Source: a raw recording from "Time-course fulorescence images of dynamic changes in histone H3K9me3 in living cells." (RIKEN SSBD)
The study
The dataset concerns Hismet-HP1aCD, a FRET probe for histone H3 lysine 9 trimethylation, in which full-length histone H3 is linked to the HP1-alpha chromodomain, between CFP and YFP. Two other movies in the set follow the probe and its H3K9R mutant through mitosis.

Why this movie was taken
It is one of five short photobleaching (FRAP) recordings in living COS-7 cells, made to compare the nuclear mobility of the probe with that of CFP-H3, a K9 reporter and the probe's W41A chromodomain mutant. This one shows the probe itself. Confocal strip, 36 x 9 µm, across one nucleus. Top: CFP fluorescence in grey (440 nm excitation), showing where the tagged protein is, not a FRET ratio. Bottom: the same strip in a dye-free channel, inferred to be transmitted light. 30 frames, 0.17 s apart, 0 to 4.95 s; frames 1-10 precede the bleach. A spot about a quarter of the way from the left edge, near mid-height, is bleached at the start of frame 11 (1.70 s; about 40 ms, inferred). The bright band at the top of that frame is an inferred artefact of bleach light. Lightly smoothed, enlarged 3x to 0.047 µm per pixel; fixed contrast, no fading correction. Temperature unknown.

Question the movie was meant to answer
How does CFP fluorescence in and around the bleached spot behave after the bleach, over the few seconds recorded?

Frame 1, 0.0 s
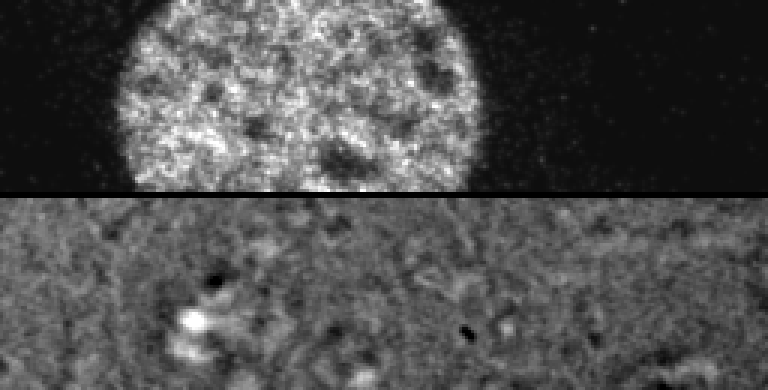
The nucleus of a living COS-7 cell is expressing Hismet-HP1aCD, a probe that joins full-length histone H3 to the HP1-alpha chromodomain between CFP and YFP. Histone H3 normally pairs with H4 and wraps DNA in nucleosomes, where in other cells it stays for hours. Chromodomains bind trimethylated lysine 9 more briefly, typically exchanging within seconds. The design assumes that the H3 part is built into chromatin and that the chromodomain then docks on the methylated tail, probably its own, changing FRET. This CFP view reports only where the probe is.

The bleach asks whether the probe is really held by chromatin: freely diffusing protein should refill a small spot within a second or so, whereas nucleosomal probe should leave a lasting hole.

Before the bleach, the probe is strongly nuclear, filling a cross-section about 17 µm wide with a sharp edge and leaving the cytoplasm near background, so little is visible outside. Within the nucleus it is patchy, with brighter chromatin-like areas and several dim pockets, the larger ones probably nucleoli, although single-pixel grain is largely detector noise. This pattern fits chromatin association but cannot prove it, since a mobile nuclear protein could also avoid nucleoli. The future bleach region is still fluorescent.

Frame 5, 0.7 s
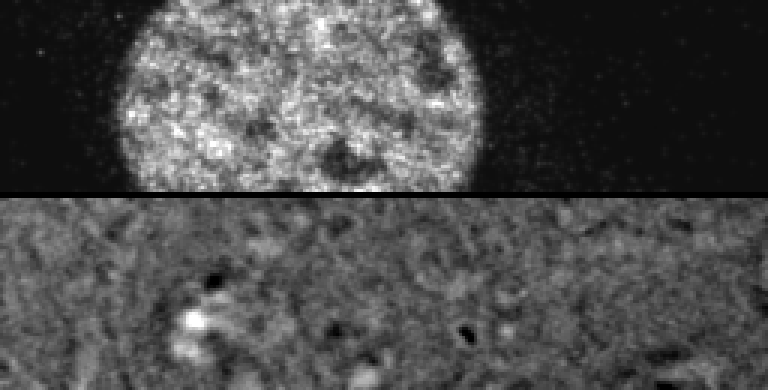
The probe's distribution holds steady over these 0.7 s, as expected for a resting nucleus before the bleach. The nuclear edge and the dim pockets, including the large probable nucleolus, stay in place from frame to frame, so these are real probe-poor regions. The finer bright grains come and go between frames, too inconsistently to be read as chromatin moving.

A steady pattern does not show that individual probe molecules are still. Proteins that bind and leave chromatin within seconds would give the same picture, as long as arrivals balance departures. Only the bleach, by marking one group of molecules, can separate these cases.

Two points matter for reading it. The nucleus does not visibly drift or fade under this imaging, so a later local loss should be attributable to the bleach. A small dim pocket also already lies close to the intended bleach spot, and should not be counted as part of the bleached hole.

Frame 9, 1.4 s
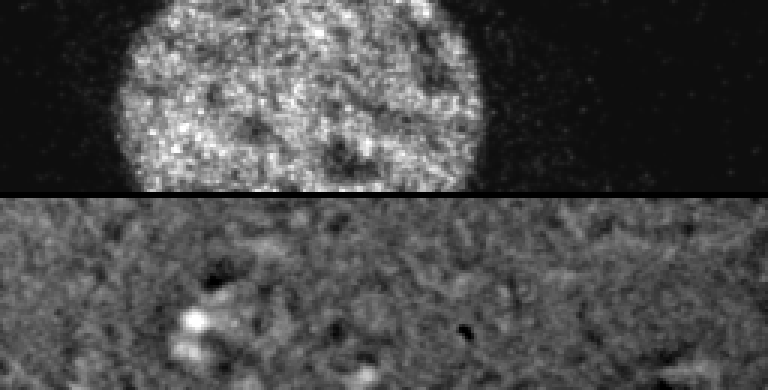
The nucleus remains at rest, and the probe's distribution shows no change beyond flicker between frames. The nuclear edge, the large probable nucleolus and the smaller pockets, including those near the future bleach spot, all keep their places, and there is still no obvious overall fading.

This persistence does add something. A freely diffusing protein of this size would typically cross a pocket a micrometre or so wide in well under a second, so pockets that stay dim for 1.4 s are not chance gaps waiting to fill. Something must maintain them, probably probe binding to the surrounding chromatin, a scarcity of chromatin inside them, or partial exclusion by dense nucleolar material. These frames cannot tell which, nor how long each probe molecule stays bound.

The region to be bleached therefore has a stable, fluorescent starting level, against which loss and any recovery can be judged.

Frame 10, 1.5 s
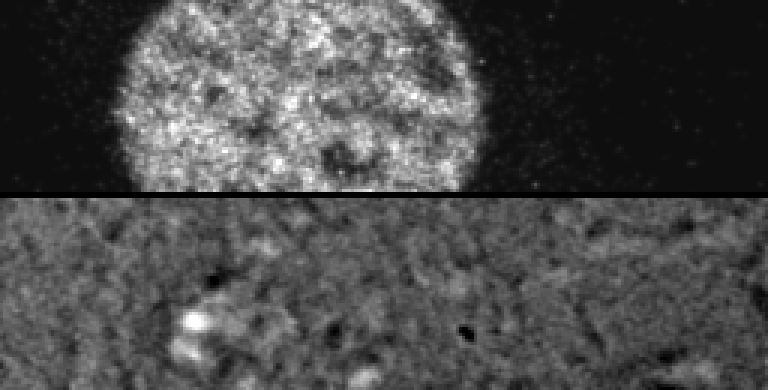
The nucleus is still at rest in this last frame before the bleach, and the probe has not visibly redistributed. The large probable nucleolus and the two smaller probe-poor pockets nearer the bleach site keep their positions. Their outlines look slightly different, but by no more than the flicker between earlier frames, so this is not evidence of chromatin moving. The transmitted-light landmarks also stay put, which argues against the cell shifting or the focus drifting.

Just before the bleach, then, the target is a probe-rich patch of chromatin, on average about 15% brighter than its immediate surroundings, with one small pocket beside it already dim. A later loss here must therefore be judged against the patch's own starting level. Whether that probe is locked into nucleosomes, cycling on and off chromatin, or partly free remains undecided, because all three could maintain this steady pattern.

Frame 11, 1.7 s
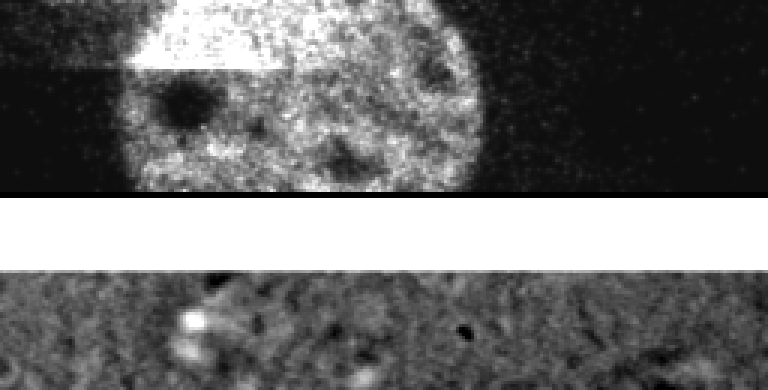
The bleach laser has destroyed CFP on the probe in one patch of chromatin, leaving a hole whose centre is nearly as dark as the cytoplasm: within 1 µm of it only about 4% of the earlier signal remains. The protein presumably stays there unseen, so the loss marks one group of molecules. The hole is about 3.5 µm across at half depth and nearly round against the earlier pattern. It looks wider than tall because its upper right side has swallowed the small pre-existing pocket.

The lines through the hole were probably scanned within tens of milliseconds of the bleach. Even so, freely diffusing protein could spread a micrometre or more meanwhile: in the companion recording of the mobile K9 reporter about 20% of the signal is left or already back in this frame. So deep a hole hints that most probe is restrained. The soft rim probably reflects the beam's flanks, since the companion CFP-H3 recording has a similar one.

Dimming reaches well beyond the hole, from about a third lost just outside it to about an eighth at 2-3 µm. This could be stray bleaching or loss of mobile probe; later frames must decide. The other pockets and the visible transmitted-light landmarks stay in place.

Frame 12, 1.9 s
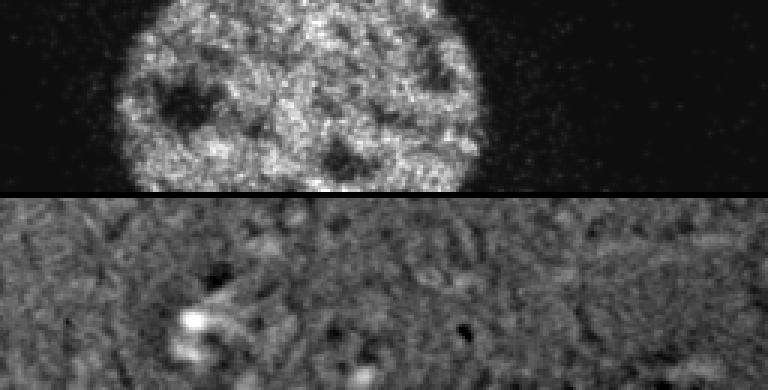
Most of the bleached probe stays where it was, so the chromatin still carries a clear hole in the same place 0.17 s later. The hole has nevertheless softened: the signal within 1 µm of its centre has risen from about 4% to 10% of its starting level, and its rim has brightened slightly. Beyond 2 µm the dim surround is unchanged.

A mainly free pool is unlikely: in the companion recording the K9 reporter has already regained about 60% of its starting level at this point. The modest early refilling would suit a small mobile fraction, perhaps probe not yet built into nucleosomes, moving in from the neighbouring nucleoplasm. Reversible dark states of fluorescent proteins can also restore light without any protein moving (PMC4169462). The companion CFP-H3 hole, bleached the same way, brightens by only about one percentage point, so CFP photophysics alone probably does not explain the whole gain, although the probe's YFP could behave differently.

The bright band has vanished, supporting its reading as bleach light. It uncovers a faintly dim area just above the hole, which was already somewhat probe-poor and has lost a further sixth or so to stray bleaching. The distant pockets and the transmitted-light landmarks stay in place, so the nucleus has not shifted.

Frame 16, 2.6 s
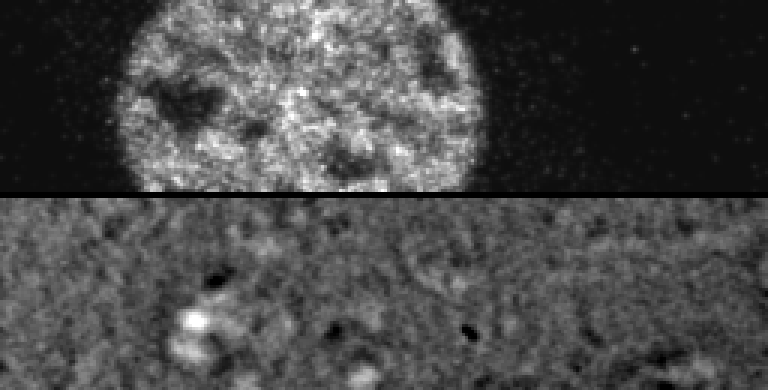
A minority of the probe is refilling the bleached patch while most stays with its chromatin. About 0.9 s after the bleach the hole is in the same place and still far darker than the surrounding nucleus, but within 1 µm of its centre the signal has crept from about 10% of its starting level at 1.9 s to about 15%. Frame-to-frame flicker in the outline hides this gain from the eye.

The probe therefore looks mixed: a small pool that moves within a second, over a large retained population. The companion recordings bracket it, the CFP-H3 hole standing at only about 4% by this time and the K9 reporter above 90%. The mobile pool may be probe not yet incorporated, while incorporation of the H3 part into nucleosomes is the likeliest anchor for the rest. Chromodomain binding alone is not yet excluded, because HP1 in other cells exchanges over seconds (PMC2701926) and less than one second has passed here.

The small pocket beside the hole, the large probable nucleolus and the main transmitted-light landmarks stay put, so drift is not preserving or reshaping the hole. One small dark granule near the nuclear edge has just jumped about 0.2 µm on its own, probably a vesicle outside the nucleus.

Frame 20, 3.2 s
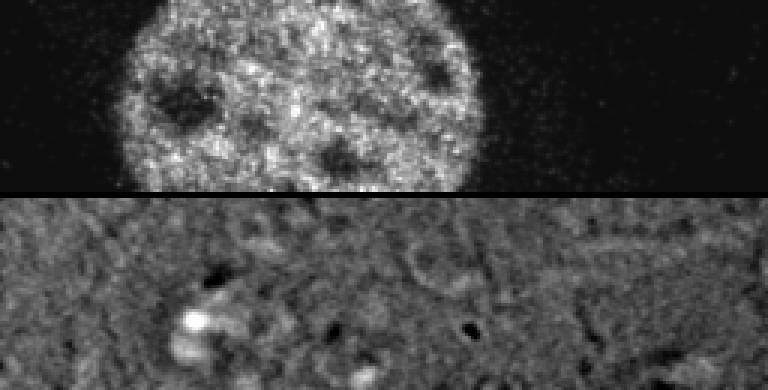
The chromatin keeps holding most of its bleached probe. About 1.5 s after the bleach, the hole remains in place and clearly darker than the surrounding nucleus. Its rounder outline in this frame is flicker, but its interior has brightened a little since 2.6 s, averaging about 17% of its starting level over the last four frames. The dim surround does not spread outward, as it would if most bleached molecules were drifting away.

For a hole about 1.5 µm in radius, this persistence means that most of the probe spreads with an effective diffusion coefficient well below about 0.2 µm²/s, far slower than free protein of this size. Nucleosomal H3 remains the likeliest anchor. HP1α at heterochromatin foci of mouse cells recovers with a half-time of roughly 7-11 s (PMC2701926), so 1.5 s is too short for the retained signal alone to exclude binding through the chromodomain; the W41A mutant tests this more directly.

The large probable nucleolus only flickers in outline, and the main transmitted-light landmarks stay put.

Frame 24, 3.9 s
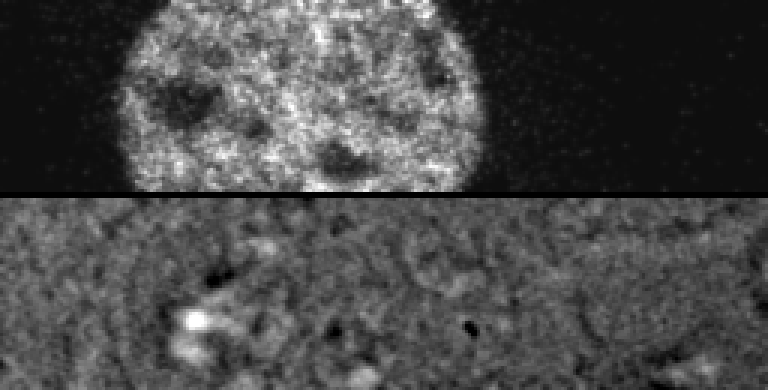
The chromatin is still holding most of its bleached probe 2.2 s after the bleach. The hole stays in place, about 3 µm across at half depth, and remains darker than the unbleached probable nucleolus. Its edge and interior vary between frames, but its average level, about 17% of the starting signal, is no higher than over the preceding interval, so the early refilling has slowed markedly.

This time course supports a minor fast component, spent largely within the first second or so, over a large, slow one. The fixed position also fits probe carried on chromatin, which in other cells shifts only a fraction of a micrometre in seconds. Nucleosomal H3 remains the likeliest anchor. Chromodomain binding with HP1's half-time of about 7-11 s (PMC2701926) could by now have produced a gain of this size, but it should keep filling at a nearly steady pace rather than flatten. The flattening therefore argues against exchange as the whole explanation, though slow exchange could still hide in this noise.

The nucleolus and smaller pockets only flicker in outline, and the main transmitted-light landmarks stay put, so drift is not masking recovery.

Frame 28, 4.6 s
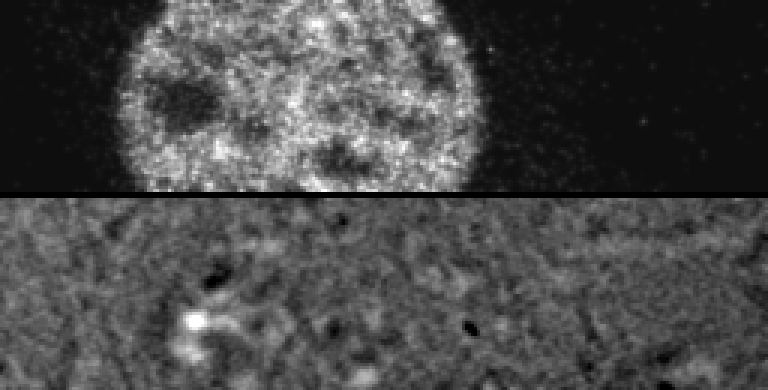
The chromatin keeps its bleached probe in place, and 2.9 s after the bleach any further recovery is too small to resolve. The hole, still about 3 µm across at half depth and darker than the probable nucleolus, neither clearly contracts nor spreads, and its interior averages about 18% of its starting level. Individual bright grains inside it come and go between frames, so they are not probe arriving. The nucleolus becomes more ragged in outline, but only within its usual flicker.

Each quiet second tightens the limit: most of the probe now behaves as if its effective diffusion coefficient is about 0.05 µm²/s or less. That again favours H3 held in nucleosomes, though three seconds cannot separate residence of minutes from hours.

This immobility says little about whether the chromodomain is docked. A nucleosomal probe would stay put with its chromodomain bound to methylated lysine 9 or swinging free, so FRET, not this CFP view, must report docking.

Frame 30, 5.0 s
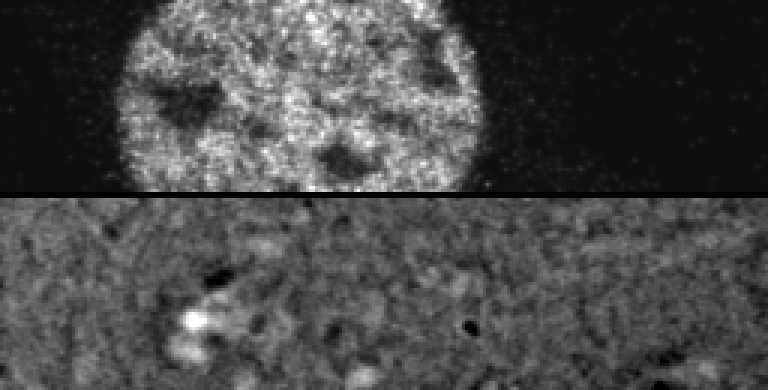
The chromatin still holds most of its bleached probe as the recording ends, 3.25 s after the bleach. The hole looks rounder at 4.8 s and more wedge-shaped now, but it stays about 3 µm across at half depth, so this is the usual flicker rather than refilling from one side. The unbleached nucleolus and pockets change outline just as much, and the main transmitted-light landmarks stay put.

Overall, the signal within 1 µm of the hole's centre rose from about 4% of its starting level to 10% in the first 0.17 s, reached about 17% by 1.5 s after the bleach, and ends at 18-19%, a late creep barely above the noise. The companion CFP-H3 hole ends at only about 5-6% and the K9 reporter's at about 95%. The probe therefore behaves mostly like the histone, with a mobile minority of very roughly 15% that CFP-H3 nearly lacks, perhaps unincorporated probe. If the retained molecules were exchanging, so slow a late gain would imply a typical stay of tens of seconds or longer. That fits H3 built into nucleosomes better than the chromodomain's rapid binding alone, but cannot prove incorporation. Longer imaging, more nuclei and the W41A recording would be needed to measure the stay and the chromodomain's contribution.

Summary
Hismet-HP1aCD joins histone H3 to a chromodomain that can dock on trimethylated lysine 9. Its H3 part should anchor it in nucleosomes, while chromodomain contacts usually last only seconds. From 0 to 1.5 s, the probe filled the nucleus in a steady, patchy pattern, avoiding a probable nucleolus and smaller pockets, with little signal in the cytoplasm. At 1.7 s the bleach destroyed CFP in one probe-rich chromatin patch, leaving a nearly round hole about 3-3.5 µm across at half depth, with a dimmer halo. Over the next second or so the interior refilled slightly, then nearly levelled off, while the hole stayed in place until 4.95 s. The nuclear edge, probe-poor pockets and main transmitted-light landmarks also held position, so drift did not preserve it. Most probe therefore behaved as a chromatin-held protein, probably through nucleosomal H3, alongside a small mobile pool.

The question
CFP fluorescence within 1 µm of the spot's centre falls to about 4% of its starting level at 1.7 s, rises to 10% by 1.9 s and about 17% by 3.2 s, then creeps to 18-19% by 4.95 s, barely above the noise. Around the hole, signal stays reduced to about 70% at 1.6-2 µm and 87% at 2-3 µm, with little refilling or spreading, as expected of stray bleaching of anchored probe. The companion recordings give the scale: the CFP-H3 hole ends at about 5-6%, while the K9 reporter regains 60% in 0.17 s and about 95% by the end. The movie answers clearly that most bleached probe is not replaced within 3.25 s, and that a minority of very roughly 15% is. That fraction remains approximate because of grain and possible photophysics. The movie cannot show longer recovery, FRET or lysine 9 binding, and each recording is one nucleus.

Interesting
1. The probe refills more than CFP-H3 does, mainly in the first second. An unincorporated pool could explain this, perhaps slowed by transient chromodomain contacts, since it seems to refill more slowly than the K9 reporter. Reversible CFP dark states are less likely to explain it all, because the CFP-H3 hole gains only about one percentage point in the first 0.17 s, but YFP photophysics remains possible. Confidence is moderate that the difference between these two nuclei is real, low for its cause. More nuclei, the W41A mutant, and repeating the bleach in fixed cells would test it.

2. Probe-poor pockets flanked the target before the bleach, and the later hole runs into them. Its irregular, widened outline largely follows this local organisation: relative to the pre-bleach pattern the hole is nearly round. Confidence is high. The pockets could be nucleoli, speckles or chromatin-poor nucleoplasm; a DNA dye with nucleolar and speckle markers would distinguish them.

3. In transmitted light, a small dark granule near the nuclear edge shifts roughly 0.3 µm between 1.9 and 3.9 s, about 0.2 µm of it in one step near 2.5 s, while its neighbours stay put. It could be a cytoplasmic vesicle above or below the nucleus, moving locally rather than with the cell. Confidence is moderate that it moved, low for its identity. Tracking it longer with organelle dyes and nocodazole would test this.

